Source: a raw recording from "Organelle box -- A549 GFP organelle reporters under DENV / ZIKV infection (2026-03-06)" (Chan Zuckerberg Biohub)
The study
Live A549 human lung adenocarcinoma cells, each well carrying one GFP-tagged organelle marker, were imaged in 3D every 6 h on a spinning-disk confocal under four conditions: two uninfected replicate wells, Dengue virus and Zika virus. Filming began a few hours after virus was added to the infected wells; no dose is given.

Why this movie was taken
It is one of many fields collected to compare organelles with and without infection, and was not chosen for what it shows. This field is an uninfected control, well B2. Left, in grey: GFP-tagged TOMM70, marking the mitochondrial outer membrane, as a maximum projection that may not span the full cell depth (gamma 0.7, fixed contrast; the brightest parts can saturate). Right: label-free phase, one plane, reconstructed from brightfield. Both panels show the same field at 0.353 µm per pixel. There are only 4 frames, at 0, 6, 12 and 18 h after the first, so cells can move, divide or detach unseen between them. No channel marks nuclei or infection. Bleaching, drift and focus are uncorrected.

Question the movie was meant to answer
In uninfected cells, what do the distribution and shape of the TOMM70 signal, and the cells' number, shape and arrangement, look like over 18 h, and does anything change?

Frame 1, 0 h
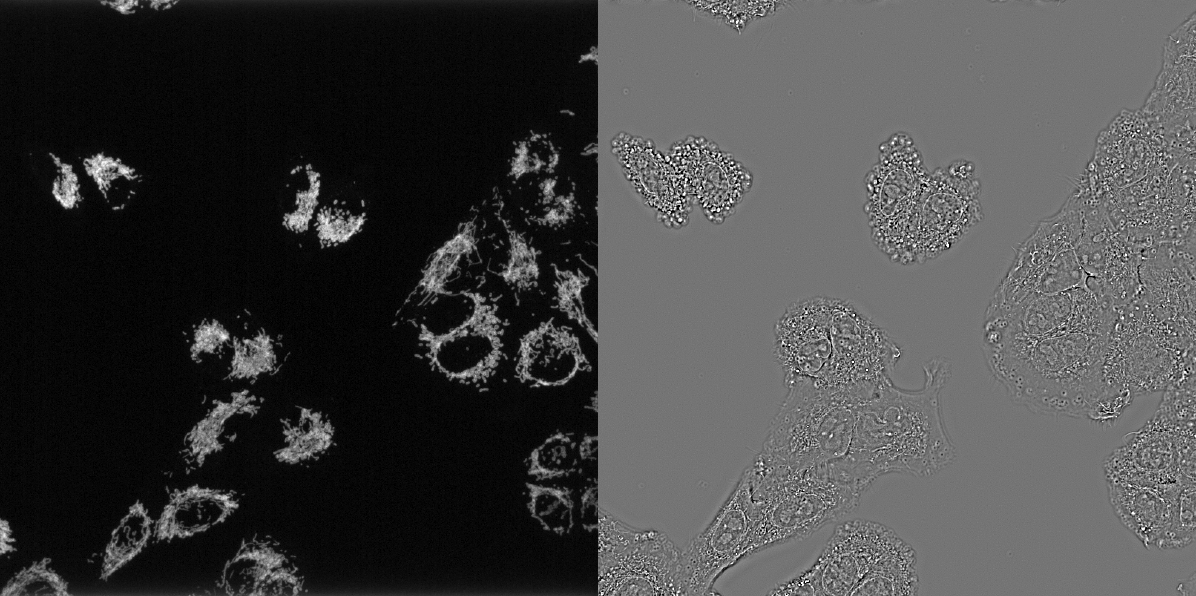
These A549 cells are lung epithelial tumour cells growing as islands on bare substrate, and TOMM70-GFP outlines the mitochondria inside them. TOMM70 is an outer-membrane receptor that takes precursor proteins from cytosolic chaperones for import. In other work it also links to MAVS antiviral signalling [PMC7583919], and dengue virus alters mitochondrial fusion [PMC4696832]. Mitochondria normally fuse, divide and ride along microtubules, so their layout reflects both that balance and cell shape. This uninfected well shows how far the layout varies and drifts without virus.

The population is already heterogeneous. In the large island, flat cells press together as a sheet, and their mitochondria ring the nuclei, which appear as unlabelled ovals. One cell there carries long, aligned filaments reaching into a tapering extension. Its neighbour at the island edge holds two nuclei with no boundary visible between them, so it is probably binucleate, and mostly short rods surround both. In the central chain, mitochondria gather in dense caps beside the nuclei, and one cell extends a broad, thin-edged protrusion into open space, probably exploring it.

Two isolated pairs are compact, coarsely granular and knobbly at the edge, with short mitochondria crowded to one side. They may be poorly spread, stressed or recent daughters; one frame cannot decide. Their mitochondria are about 1.6 times as bright as is typical here, which in a maximum projection probably reflects dense packing or more marker rather than cell thickness alone. Short, clustered mitochondria thus occur without infection.

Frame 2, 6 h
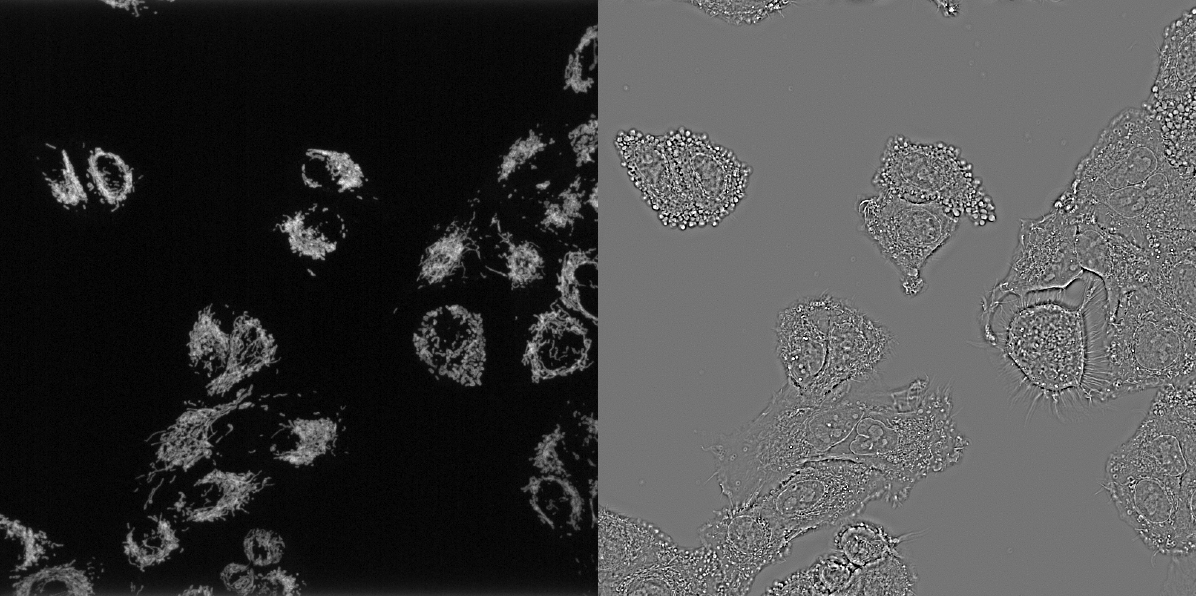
At the island edge, the cell with two nuclei has pulled in and rounded up, most likely to divide: it stands apart from its neighbours, tethered by a fringe of retraction fibres. Both nuclear spaces have given way to one round body with no nuclear outline visible in this plane, which supports a single binucleate cell entering mitosis over two adjacent cells. Its mitochondria have left the nuclear rims and spread as short rods around a central, mitochondria-poor zone. In other cells, mitotic CDK1 activates the fission protein DRP1, helping share mitochondria between daughters [PMC8595210]. Here the rods were already short, so the visible change is redistribution rather than new fragmentation. Stress or detachment remains possible without a DNA marker.

Near the lower chain, two small, round neighbours, one clearly fibre-fringed, are probably new daughters: their mitochondria taper toward a shared contact point, as at an intercellular bridge, though their division went unseen.

Elsewhere the chain cells have spread, and several now carry longer mitochondrial filaments, probably drawn out along microtubules as the cytoplasm flattens. One member of the central isolated pair has flattened and lost much of its granular border, so that compact state is at least partly reversible. Similar coarse spheres now cover a patch of the large island that was smooth before, so the state is not confined to isolated cells. Short and elongated mitochondria thus coexist without virus.

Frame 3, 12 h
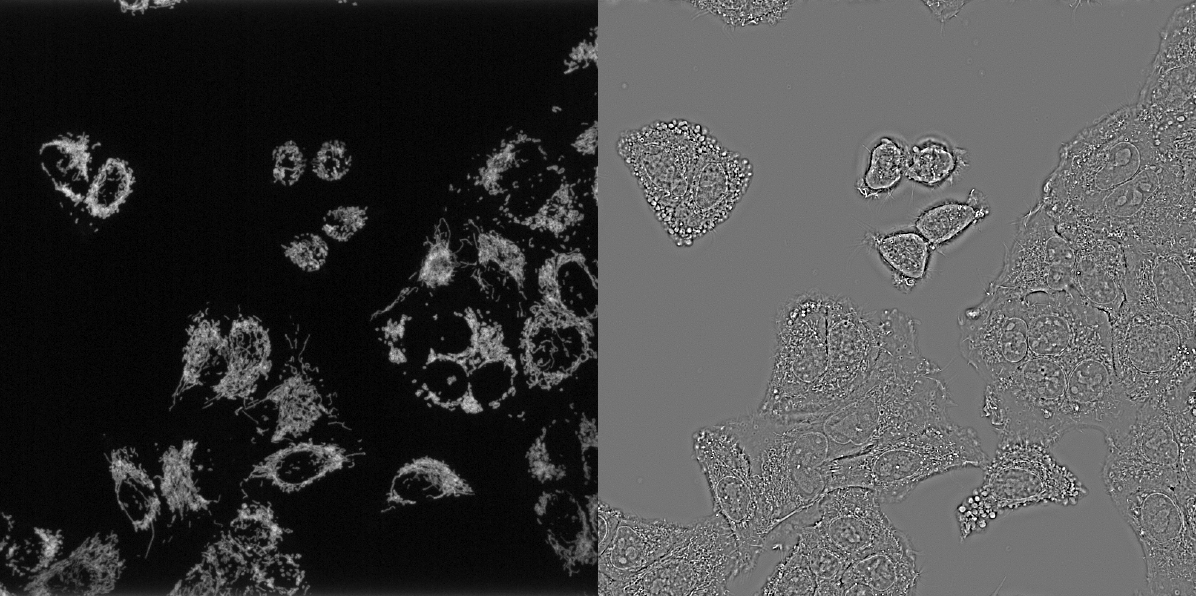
The rounded cell at the island edge has respread, supporting mitosis over detachment, but it probably failed to split cleanly. Four nuclei now sit together in its place with no clear membrane between them: three of about 160 to 170 µm² and one of about 110 µm², against two of about 200 µm² at 0 h. Their mitochondria are clumped into the gaps and along the outer rim, with a separate clump beside the smallest nucleus. Failed cytokinesis alone does not explain four nuclei: in bronchial epithelial cells, binucleate cells that divide on a bipolar spindle and fail to cleave become binucleate again, while others divide on multipolar spindles [PMC5355243]. A multipolar division with failed cleavage would fit, and the unequal nuclei hint at uneven chromosome sharing. Closely apposed daughters remain possible, as no membrane or DNA marker is present.

Both members of the central isolated pair have apparently divided: two cells are now four small ones, in two touching pairs, with short mitochondria spread through still-rounded bodies. Their TOMM70 signal has dimmed by about a third as the clusters dispersed, although these cells are rounder. The granular parent evidently could still divide, so that state need not mean terminal stress.

The small round pair by the lower chain has probably flattened into the growing sheet. A polarized cell with long, curved mitochondria and a knobbly border has moved into formerly empty substrate, origin unseen, and touches both the chain and the large island. The other isolated pair stays granular.

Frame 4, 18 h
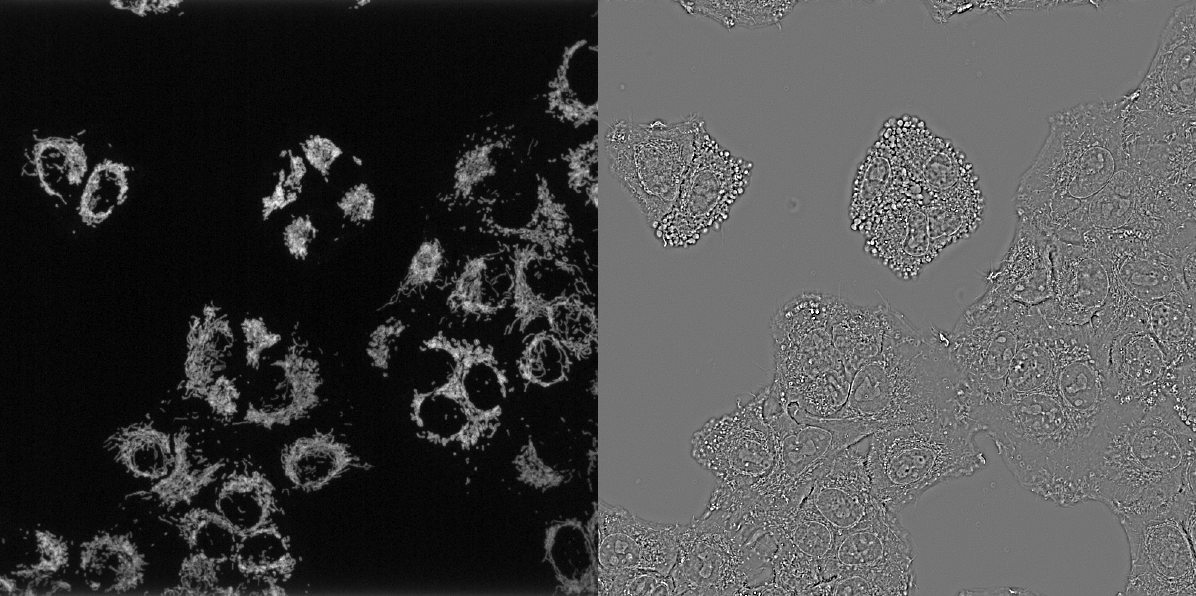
The four small cells have respread and pulled together into one compact island with a knobbly, granular border, their mitochondria packed into four dense clumps. Their TOMM70 signal brightens again, by about half, as the mitochondria regroup, so in these cells brightness follows packing. Cell-cell adhesion probably holds them together, and the rough border has returned after division. In the other isolated pair, one cell has now smoothed and flattened while its partner stays granular, so this state comes and goes without virus.

The multinucleate region persists with all four nuclei and still no clear membrane between them; the smallest remains the smallest, though it has grown. Its mitochondria have changed from scattered clumps into a more continuous bridge between three of the nuclei, while one cluster stays apart beside the fourth. This fits a shared cytoplasm, though a separate small cell around the fourth nucleus, or close-packed cells, cannot be excluded.

The chain and large island have spread until they touch, and cells now cover about 56% of the field, up from 39% at 0 h. One upper chain cell has probably divided unseen: where two nuclei lay there are now three, two of them beside compact mitochondrial clusters. The polarized migrant has gone from its site. No extra nucleus is evident in the adjoining sheets, so it may have moved out of view, detached or merged in unrecognized. Clumped, perinuclear and filamentous mitochondria still coexist, tracking cell context and division rather than one population-wide trend.

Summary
Mitochondria in these uninfected A549 cells, outlined by TOMM70-GFP, are arranged according to how each cell spreads, contacts its neighbours and divides. At 0 h, flat island cells carried networks around their nuclei, while compact isolated pairs held crowded, short mitochondria. By 6 h, a probably binucleate cell at the island edge had rounded on retraction fibres, and its already short mitochondria had moved from the nuclear rims throughout the body, as expected of mitosis. By 12 h it had respread as a region of four nuclei, probably one shared cytoplasm after an abnormal, perhaps multipolar, division. The central pair had meanwhile become four small, rounded cells. By 18 h these had respread and regrouped as one granular-bordered island, each with a dense mitochondrial clump, and mitochondria bridged three of the four nuclei of the multinucleate region. The chain and large island spread until they met. Growth, migration and adhesion thus filled open substrate while each cell kept remodelling its mitochondria, probably through fission, fusion and microtubule transport.

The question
The movie answers the question partly. All four frames show perinuclear, filamentous and clumped mitochondria coexisting, with no evident population-wide shift toward fragmentation or elongation. Individual cells do change: mitochondria disperse in the rounded cell at 6 h and in the four probable daughters at 12 h, then regroup by 18 h. Cells increase locally, most clearly from two to four in the central group between 6 and 12 h, and probably by one in the upper chain by 18 h. Cell cover rises from about 39% of the field to 43, 52 and 56%. No death is evident, but the migrant seen at 12 h is unaccounted for at 18 h. Six-hour gaps, cells crossing the field edge and one field prevent growth rates or reliable lineages. Typical mitochondrial brightness stays within about 12% of its first value and almost no pixels saturate, so strong bleaching is unlikely, but brightness in a projection follows packing and cannot measure TOMM70 abundance.

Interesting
1. The island-edge cell probably became multinucleate (6 to 18 h). That four nuclei sit together is clear at 12 and 18 h; that they share one cytoplasm is of moderate confidence, and the route is a guess. Simple cytokinesis failure should leave two nuclei, so a multipolar spindle in a binucleate parent, a known outcome in bronchial epithelial cells [PMC5355243], would fit the unequal nuclei better; tightly packed daughters could look similar. Imaging every few minutes with DNA, spindle and membrane markers would decide, and photoactivating a cytosolic protein would test for shared cytoplasm.

2. The granular, knobbly border is reversible. It smoothed in one central cell by 6 h and one cell of the other pair by 18 h, and returned in the central group after division. It also appeared in a patch of the large island at 6 h and on the migrant at 12 h, and a granular cell in another uninfected well smoothed within 6 h, so neither isolation nor infection is needed. I am confident that it reverses, but not what it is: blebs, vesicles or lipid droplets are possible. Membrane and lipid dyes, with myosin inhibition to test for blebbing, would separate these.

3. Both central cells apparently divided within the same 6 h window, which could reflect sister cells inheriting similar cycle timing. Confidence is low, since two divisions can coincide by chance. Tracking many sister and unrelated pairs with a FUCCI cell-cycle reporter would test it.

